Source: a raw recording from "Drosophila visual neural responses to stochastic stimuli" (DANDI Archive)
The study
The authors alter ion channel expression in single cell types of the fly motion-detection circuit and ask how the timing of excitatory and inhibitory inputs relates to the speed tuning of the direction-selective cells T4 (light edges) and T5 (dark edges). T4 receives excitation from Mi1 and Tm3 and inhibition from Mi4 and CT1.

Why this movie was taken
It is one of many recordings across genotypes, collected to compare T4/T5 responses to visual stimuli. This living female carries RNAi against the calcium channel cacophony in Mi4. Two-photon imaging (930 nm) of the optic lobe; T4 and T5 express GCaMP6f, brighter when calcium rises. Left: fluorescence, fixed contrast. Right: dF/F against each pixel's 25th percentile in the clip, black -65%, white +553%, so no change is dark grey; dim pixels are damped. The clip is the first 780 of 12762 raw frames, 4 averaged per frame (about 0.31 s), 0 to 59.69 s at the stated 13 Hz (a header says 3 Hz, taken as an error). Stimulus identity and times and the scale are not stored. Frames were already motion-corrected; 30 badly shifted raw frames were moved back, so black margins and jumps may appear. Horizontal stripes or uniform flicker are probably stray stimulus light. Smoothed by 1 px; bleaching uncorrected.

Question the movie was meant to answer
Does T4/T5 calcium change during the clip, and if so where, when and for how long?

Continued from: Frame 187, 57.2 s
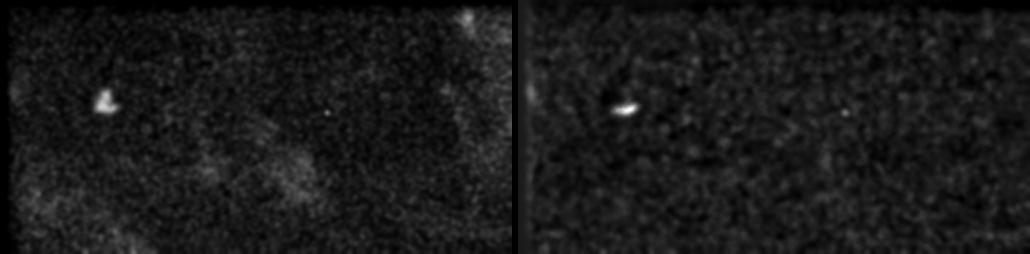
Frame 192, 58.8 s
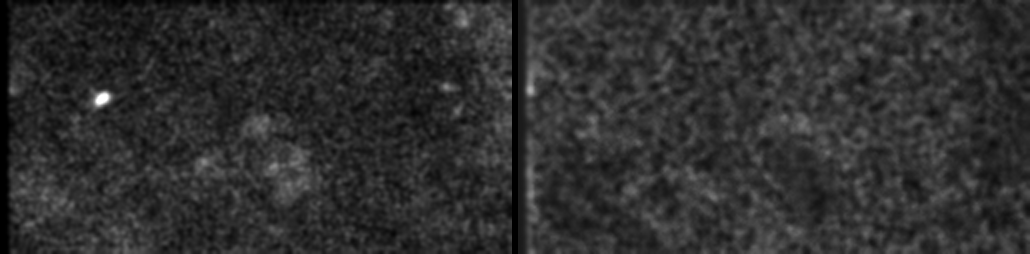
T4 and T5 are mostly at rest as the stray light begins to rise again, but a small knot beside the larger usual cluster responds. Its signal lifts at 58.5 s and at 58.8 s stands more than four times its resting scatter above its own surroundings, with faint dF/F. The larger cluster looks relatively dark, as added light would make it. The same knot brightened weakly at 10.2 s, the same interval into the first light rise, and this rise follows the time course of the first closely, 48.8 s later. A repeat at the same place and phase favours calcium entry over chance refocusing, and as the screen is brightening, T4 is the likelier source. This is the third light rise, after those that began near 8.6 and 32.6 s.

The strong dF/F at the isolated structure proves to be displacement. At 57.5 s this structure is a single spot beside a dark region where it usually lies, and the marginal puncta show the same bright and dark pairing. Both lose it by 57.8 s, although the isolated structure stays very bright in GCaMP6f, so this was not calcium being cleared. Mi4 knockdown has not abolished the response, but tuning is untested.

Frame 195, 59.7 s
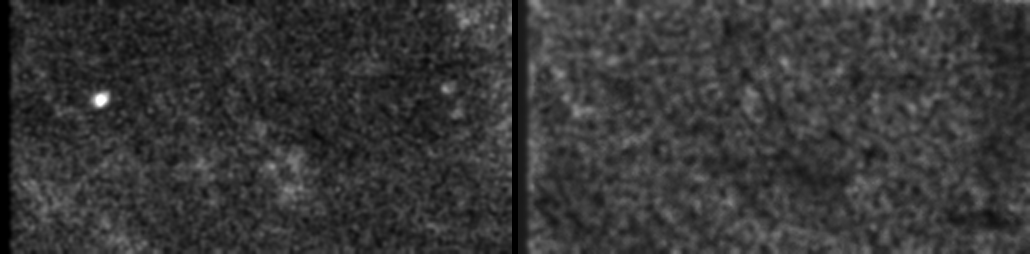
The knot beside the larger usual cluster completes a brief calcium rise, and the rest of the T4/T5 arbor is quiet when the clip ends. The knot is still raised above its surroundings at 59.1 s, weak at 59.4 s and back at rest by 59.7 s, so the event lasted about a second. Meanwhile the dark gaps are still brightening, slowing to about half the level of the earlier plateaus, and the larger cluster still looks relatively dark. In the first light rise the main wave came later than this point, so the silence elsewhere is not yet a missing response.

Across the minute, calcium rose in four main bouts, 11.7 to 13.5, 21.2 to 25.3, 33.2 to 39.7 and 46.2 to 48 s, each while the stray light was rising or falling, and never clearly while it was steady. Activity crossed the tissue one way in the first two bouts and the opposite way along a neighbouring strip in the last two. That is best explained by light and dark edges sweeping the screen and driving T4 and T5 through their retinotopic columns. Without the stimulus record and a matched control, the effect of weakening Mi4 release on speed tuning cannot be judged.

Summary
T4 and T5 become direction-selective by combining inputs from neighbouring points in space at different delays. In T4, excitation from Mi1 and Tm3 is shaped by Mi4 and CT1 inhibition. Losing cacophony should weaken Mi4's GABA release.

Here the labelled arbor was at rest most of the time and responded in bouts. Stray screen light rose over about 5 s (8.6 to 13, 32.6 to 38 and from 57.2 s), stayed high for 7 to 8 s, and fell over 4 to 5 s (20.5 to 25.8 and 46 to 50 s). Local calcium rose only during these changes: at 11.7 to 13.5, 21.2 to 25.3, 33.2 to 39.7 and 46.2 to 48 s, plus a small knot at 10.2 and 58.8 s. Steady light and darkness left the cells silent. Activity passed from one group of processes to the next, one way in the first rise and fall and the opposite way in the second. Gradually changing light with travelling responses suggests light and dark edges sweeping the screen, driving T4 and then T5 through their retinotopic columns.

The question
Yes. Calcium changes locally, for about 0.5 to 3 s at a place, mainly in the processes between the isolated bright structure, the two usual clusters and the nearby field edge. At single sites the signal halves in about 0.2 to 0.4 s after most peaks, as GCaMP6f should (it releases calcium at 1 to 5 per second [PMC5138832]).

Focus change is an unlikely cause. Jumps at 8.9, 28.9, 32.9 and 51.7 s brought no patch, while patches at 12.6, 22, 38 and 47 s came with little displacement. A second recording with the same landmarks shows the same sequence at the same times, and three other flies, including one labelled as a genetic control, respond in the same windows. Bright and dark dF/F pairs at the isolated structure (such as 13.2 and 48.6 s) are displacement.

T4 with rising light and T5 with falling light is an inference, since stimulus identity is not stored. Mi4 knockdown does not abolish these responses, but its effect on size or speed tuning cannot be judged without a matched control and known edge speeds.

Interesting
1. The site near the field edge fired in the second light rise (34.8 s) and the second fall (47.4 s) but not in the first pair, when activity ran the other way. It may be a lobula plate layer where T4 and T5 with the same preferred direction meet [PMC5582866]. Confidence is moderate. Edges of logged direction, with a z-stack to identify the layer, would test it.

2. The third light rise copies the first 48.8 s later, and the same knot brightens at the same point in both. If the stimulus cycles, processes beside the isolated structure should light up at about 61 s. The rest of this recording can test that, and would give trial averages.

3. The marginal puncta began raised and lost about a third of their signal over 8 s, far more slowly than GCaMP6f decays. They may be terminals adapting after earlier input, but the nearby neuropil dimmed too, so slow drift or bleaching would also fit (low confidence). A calcium-insensitive red marker would separate these.

